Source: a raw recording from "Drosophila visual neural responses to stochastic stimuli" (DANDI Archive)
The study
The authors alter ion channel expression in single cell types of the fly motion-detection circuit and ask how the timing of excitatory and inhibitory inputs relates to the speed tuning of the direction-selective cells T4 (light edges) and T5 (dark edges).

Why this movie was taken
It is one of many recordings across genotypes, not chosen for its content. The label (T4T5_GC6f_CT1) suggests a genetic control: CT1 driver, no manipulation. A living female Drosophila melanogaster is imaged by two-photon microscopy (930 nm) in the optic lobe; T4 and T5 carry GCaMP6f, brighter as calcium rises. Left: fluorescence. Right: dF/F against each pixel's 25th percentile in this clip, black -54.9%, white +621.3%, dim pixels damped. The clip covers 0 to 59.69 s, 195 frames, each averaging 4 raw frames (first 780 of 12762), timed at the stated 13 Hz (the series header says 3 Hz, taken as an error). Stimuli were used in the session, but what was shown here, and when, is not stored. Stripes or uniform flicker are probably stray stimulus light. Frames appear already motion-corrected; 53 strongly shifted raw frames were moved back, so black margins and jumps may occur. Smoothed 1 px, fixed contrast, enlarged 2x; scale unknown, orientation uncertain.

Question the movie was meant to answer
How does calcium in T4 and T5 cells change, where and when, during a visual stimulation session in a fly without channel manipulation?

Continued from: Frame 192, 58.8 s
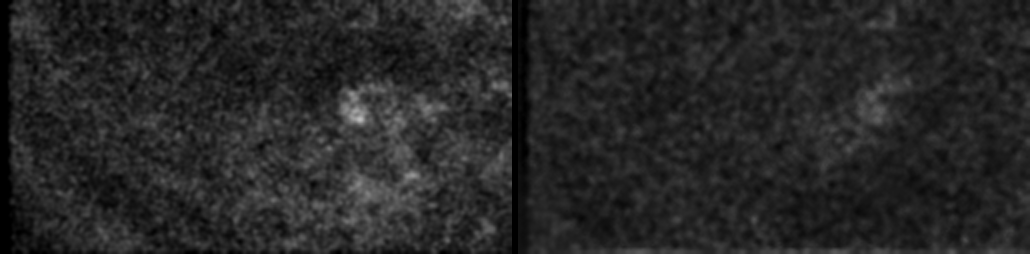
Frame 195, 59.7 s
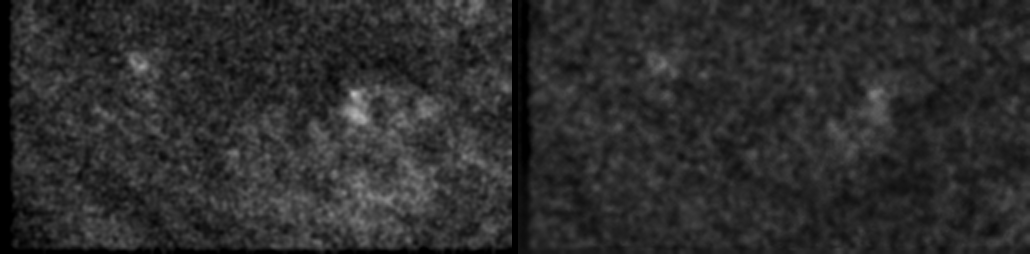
The T4/T5 cells of the upper cluster hold their modest calcium rise, and a second site joins them as stray light keeps climbing. The cluster's two lobes stay in the same place from 58.8 to 59.7 s, at nearly twice their dark level, with a slight dip at 59.4 s. GCaMP6f would usually have decayed noticeably after one brief influx, so calcium entry probably continues. The slightly low dF/F in the lower patch reflects the added light on bright tissue, and does not count against activity beside it.

At 59.7 s a compact spot emerges in the distant neuropil. A spot in almost the same place opened the first wave at 11.4 s, again after the upper cluster had risen and about 3 s into the brightening. It is probably the first group of columns reached by a light edge on its next pass, although it is weaker so far and only one time point is available.

The clip ends before a wave can be followed. The stimulus itself is not recorded, so its identity rests on the stray light and on this repetition.

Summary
T4 and T5 cells detect the direction of moving light and dark edges. From other work, preferred motion depolarises them by combining offset excitation and inhibition, including from CT1, and calcium enters. Here the population was quiet at 0 to 8 s, 27.4 to 32.3 s and 48.0 to 57.8 s. Between these rests, four waves of calcium crossed the retinotopic array. At 11.4 to 13.8 s activity ran from the distant neuropil to the patch and the tissue edge, late in a brightening of stray light. At 24.0 to 26.2 s it ran the same way as the light fell. At 33.2 to 35.4 s the strongest wave ran in the opposite direction, early in the next brightening, and lit a curved bundle with clusters at both ends. At 45.2 to 47.4 s a weaker wave ran that way as the light fell again. The light cycle restarted at about 57 s, and the upper cluster and a distant spot rose once more. The brain shifted briefly several times, but by far less than the activity travelled.

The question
Calcium changed as brief local rises, passing from site to site within about 2 s, and mostly decaying within about a second. Light or dark edges moving across the visual field in two opposite directions, with T4 and T5 cells responding in turn, would explain the order, its reversal and the link to rising or falling light. The stimulus is inferred, not recorded. Support comes from other flies of the dataset: two further controls have nearly the same stray-light time course and peak with the first and third waves, and a fly with CT1 output blocked shows all four sweeps at about the same times. T4 cannot be separated from T5 cell by cell. Stray light adds a similar amount everywhere and distorts dF/F, and movement makes single amplitudes uncertain. One presumed control shows nothing about channel effects.

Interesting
First, the order of activation reversed between the first two and last two waves. I am confident of the reversal and fairly confident that it reflects edge direction. The stored stimulus log and receptive-field mapping would test it.

Second, some sites favoured one direction: a bundle in the distant neuropil was strong only in the first wave, and neurites at the tissue edge were strong only in the inward ones. This may be direction selectivity of T4/T5 subtypes, but with single trials and some movement confidence is low to moderate. Repeated edges in more directions, with lobula plate layers marked, would settle it.

Third, the upper cluster held about twice its dark level during both bright phases, long after the wave had passed. Prolonged calcium entry or a small change in focus could cause this; confidence is moderate that the rise is real, low for its cause. A calcium-insensitive red marker in the same cells, with bright and dark screens held still, would distinguish them.

